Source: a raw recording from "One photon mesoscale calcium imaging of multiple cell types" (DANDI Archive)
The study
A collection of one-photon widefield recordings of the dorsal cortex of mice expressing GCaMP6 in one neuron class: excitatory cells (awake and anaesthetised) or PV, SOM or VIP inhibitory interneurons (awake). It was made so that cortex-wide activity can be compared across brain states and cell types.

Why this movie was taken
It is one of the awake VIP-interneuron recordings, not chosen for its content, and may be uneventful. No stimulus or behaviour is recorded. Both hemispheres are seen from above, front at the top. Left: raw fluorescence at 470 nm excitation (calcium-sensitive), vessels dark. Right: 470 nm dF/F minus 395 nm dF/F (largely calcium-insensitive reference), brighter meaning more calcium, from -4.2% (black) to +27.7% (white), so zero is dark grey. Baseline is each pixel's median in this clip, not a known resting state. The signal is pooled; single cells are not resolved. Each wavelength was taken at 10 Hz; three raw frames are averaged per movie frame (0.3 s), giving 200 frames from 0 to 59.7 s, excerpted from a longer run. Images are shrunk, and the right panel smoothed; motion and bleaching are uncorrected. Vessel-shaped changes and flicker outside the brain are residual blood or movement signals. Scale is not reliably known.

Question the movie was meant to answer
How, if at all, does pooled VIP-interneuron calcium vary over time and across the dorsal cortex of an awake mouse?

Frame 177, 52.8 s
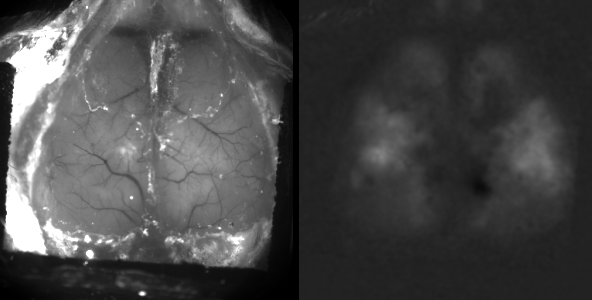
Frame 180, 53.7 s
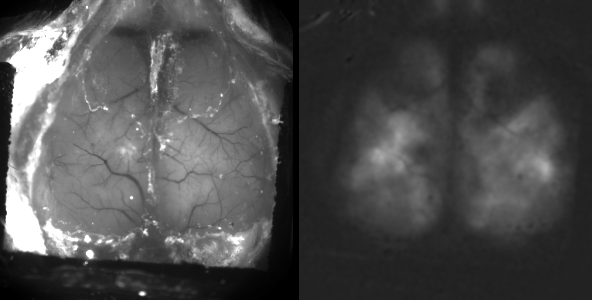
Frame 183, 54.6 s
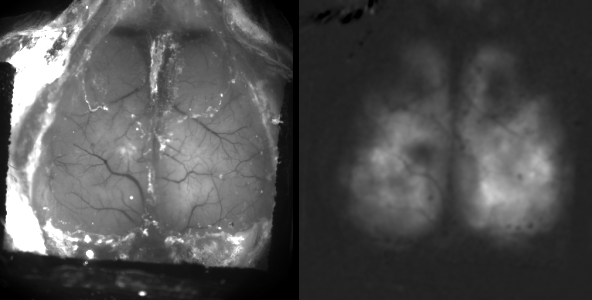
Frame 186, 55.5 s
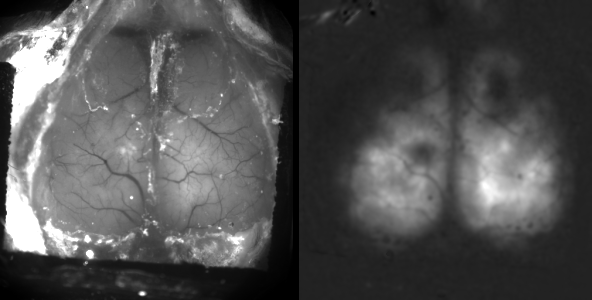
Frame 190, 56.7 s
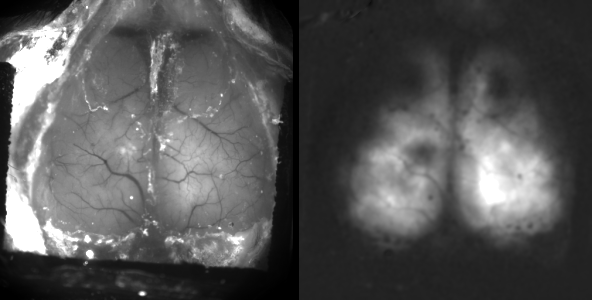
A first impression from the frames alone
Pooled VIP calcium switches from a patchwork of small rises and lows to one ordered, large, sustained activation. Seen: for about 51 s activity is a mosaic of rises of a few percent (up to about 9%) beside lows, lasting roughly one to a few seconds. From 51.9 s nearly the whole surface rises. Lateral areas lead at 52.8 s, posterior areas fill in by 53.7-54.3 s, and right posterior cortex reaches the display ceiling (27.7%) from 56.4 to 59.4 s. The focal lows disappear, apart from places that simply rise less. Known from other work: VIP cells are strongly recruited by locomotion and arousal. Inference: this looks like a change of regime, with a shared drive overriding regional competition, rather than a larger version of the earlier bursts. The seconds-long spread is slow for purely synaptic recruitment, so delayed neuromodulatory build-up or successive inputs are possible. The stimulus, behaviour and end of the event are all missing.

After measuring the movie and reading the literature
VIP-cell surge across the cortex accompanies movement
In each of three mice, one class of inhibitory cells brightened over most of the imaged brain surface, least at the front, during a single episode in which the picture outside the brain also moved, and local flickering did not shrink during the surge.

What cannot be tested comes first: there is no running, whisker, pupil or stimulus record, so the cause of this event is inferred, and one event per mouse cannot show two discrete regimes.

For about 50 s pooled VIP calcium is a shifting mosaic with a mean near zero (maximum 2.06%). Then nearly all of the imaged cortex brightens, to 13.0% in the mean, by 53.7 s covering every brain pixel above 1%. The 470 nm signal alone rises 15-16% over visual cortex while the inferred reference falls 2-3.5%, so subtraction did not create it. The excerpt does hide the event's end and frequency, and median baselining makes 'lows' relative.

Lateral cortex reaches half its plateau at 52.2 s, posterior cortex at 54.3 s. That order occurs in 2 of 3 VIP mice; in VIP09 all non-frontal groups rise together. Here the lateral rise began as a local burst near 50 s. The front quarter rises least in 3 of 3 mice, whereas a posterior maximum is clear in 1 of 3.

The event coincides with movement outside the brain in 3 of 3 VIP mice (AUC 0.97, 0.92, 0.83), and PV03 brightens with movement too, so it is not particular to VIP cells. Against movement as a sufficient cause, brief movement frames at rest were not followed by a rise in VIP14 or VIP11, and lateral cortex rose before any movement I could detect. Whisker movement leads walking by 0.5-5 s (PMC10238096), which could explain the lateral lead; whiskers were not recorded.

The first reader proposed that shared drive overrides regional competition. Local change did not shrink in 3 of 3 mice: 1.12 to 1.20% here, within the range of quiet windows; 0.53 to 0.66% in VIP11, unchanged when moving frames are dropped; 0.43 to 0.92% in VIP09 at its peak, where movement cannot be excluded. Suppression of the mosaic is therefore unsupported. Part of the idea survives: left-right match falls in 2 of 3 mice (0.43 to 0.28; 0.46 to 0.41, and 0.33 without movement), and quiet patterns explain less of the plateau in those two. In this movie only one plateau interval is movement-free.

The nearest work opened is cortex-wide VIP activation by reward and punishment (PMC9683790), with locomotion responses in V1 (PMC5030095). What remains new is modest: a spontaneous pooled map, weakest frontally, with local fluctuation retained. The source paper was not found, and the record reports no such result.

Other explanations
1. Change of regime in which shared drive overrides regional competition. Against: local fluctuation is not reduced in 3 of 3 VIP mice; in VIP11 0.65% in movement-free plateau intervals (n = 15) v 0.53% in still quiet ones. For: left-right match falls in 2 of 3 mice, including VIP11 without movement (0.46 to 0.33), and quiet-component variance falls in those two (0.76 to 0.53; 0.72 to 0.57). So a partial change of pattern is plausible; suppression of local activity is not. Bimodality untestable with one event per mouse. Full override 0.1; partial reorganisation along with added drive 0.4.
2. Slow neuromodulatory build-up as the cause of the order. Fits 2-4 s in VIP14; in VIP09 all non-frontal groups reach half by 27.0 s. No sensor record. 0.2. Cholinergic drive in general is compatible with the best explanation.
3. Blood-volume or movement artefact as the main signal. Against: 470 nm alone rises 15-16%, image shift at most 0.04 px. For some contamination: vessel outlines, inferred 395 nm fall of 2-3.5%, outside-brain change up from 0.18 to 0.29%. 0.04.
4. Unrecorded stimulus, startle or arousal with little movement. VIP cells respond across cortex to reward and punishment (PMC9683790). Cannot be excluded. 0.12.
5. Seizure-like event. Local dynamics persist and the other two VIP events recover. About 0.01.

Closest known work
NEAREST: PMC9683790 (opened, passages): reward and punishment activate most VIP cells across cortical areas, with regional timing differences and modulation by pupil and running. Same: cortex-wide VIP recruitment. Differs: task reinforcers, two-photon and photometry, not a spontaneous pooled map.
PMC5030095 (opened, passages): locomotion raises VIP activity in V1, and most VIP cells remain responsive in darkness. Differs: V1 only, speed measured.
PMC5946730 (opened, passages): locomotion increases activity in most VIP cells in V1. Same difference.
PMC10238096 (opened, passages): broadly synchronised cholinergic/noradrenergic state signal; whisker movement leads walking by 0.5-5 s. Differs: axons and cholinergic interneurons.
PMC10120783 (opened, passages): widefield activity around locomotion; the VIP class is not isolated.
PMC11424404 (opened, first part): silencing VIP cells weakens the link of V1 spiking to facial motion; no VIP map.
LEFT AS NEW, at most: the pooled map of a spontaneous event that is weakest frontally, and local fluctuation that does not shrink under it.

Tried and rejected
Whole-image registration as a movement measure: at most 0.04 px and too insensitive; replaced by outside-brain frame change, which detects the visible VIP09 movement. 3-SD onset times: confounded by the preceding lateral burst. Frontal half-times: plateau too small. Bimodality histograms: one event per clip, undecidable. First PV03 mask took in bright non-brain edges; a brain box was used. SLC12 and SOM11 'event' windows in a check were arbitrary halves. The VIP09 plateau window in a check was the decay; the peak was added in a check. My first draft called all VIP events posterior-weighted: withdrawn, true clearly in 1 of 3. Equal-length quiet windows overlap, so their fractions are descriptive, not p-values. EXCERPTING AND PROCESSING: a 60-s excerpt makes the event look unique and cuts its end; the per-clip median makes rest look like zero and creates relative 'lows'; 0.3-s averaging and slow GCaMP kinetics limit order to about a frame; pooling through depth and light scatter blur areas. None produces a 13% mean rise, seen also in 470 nm alone.

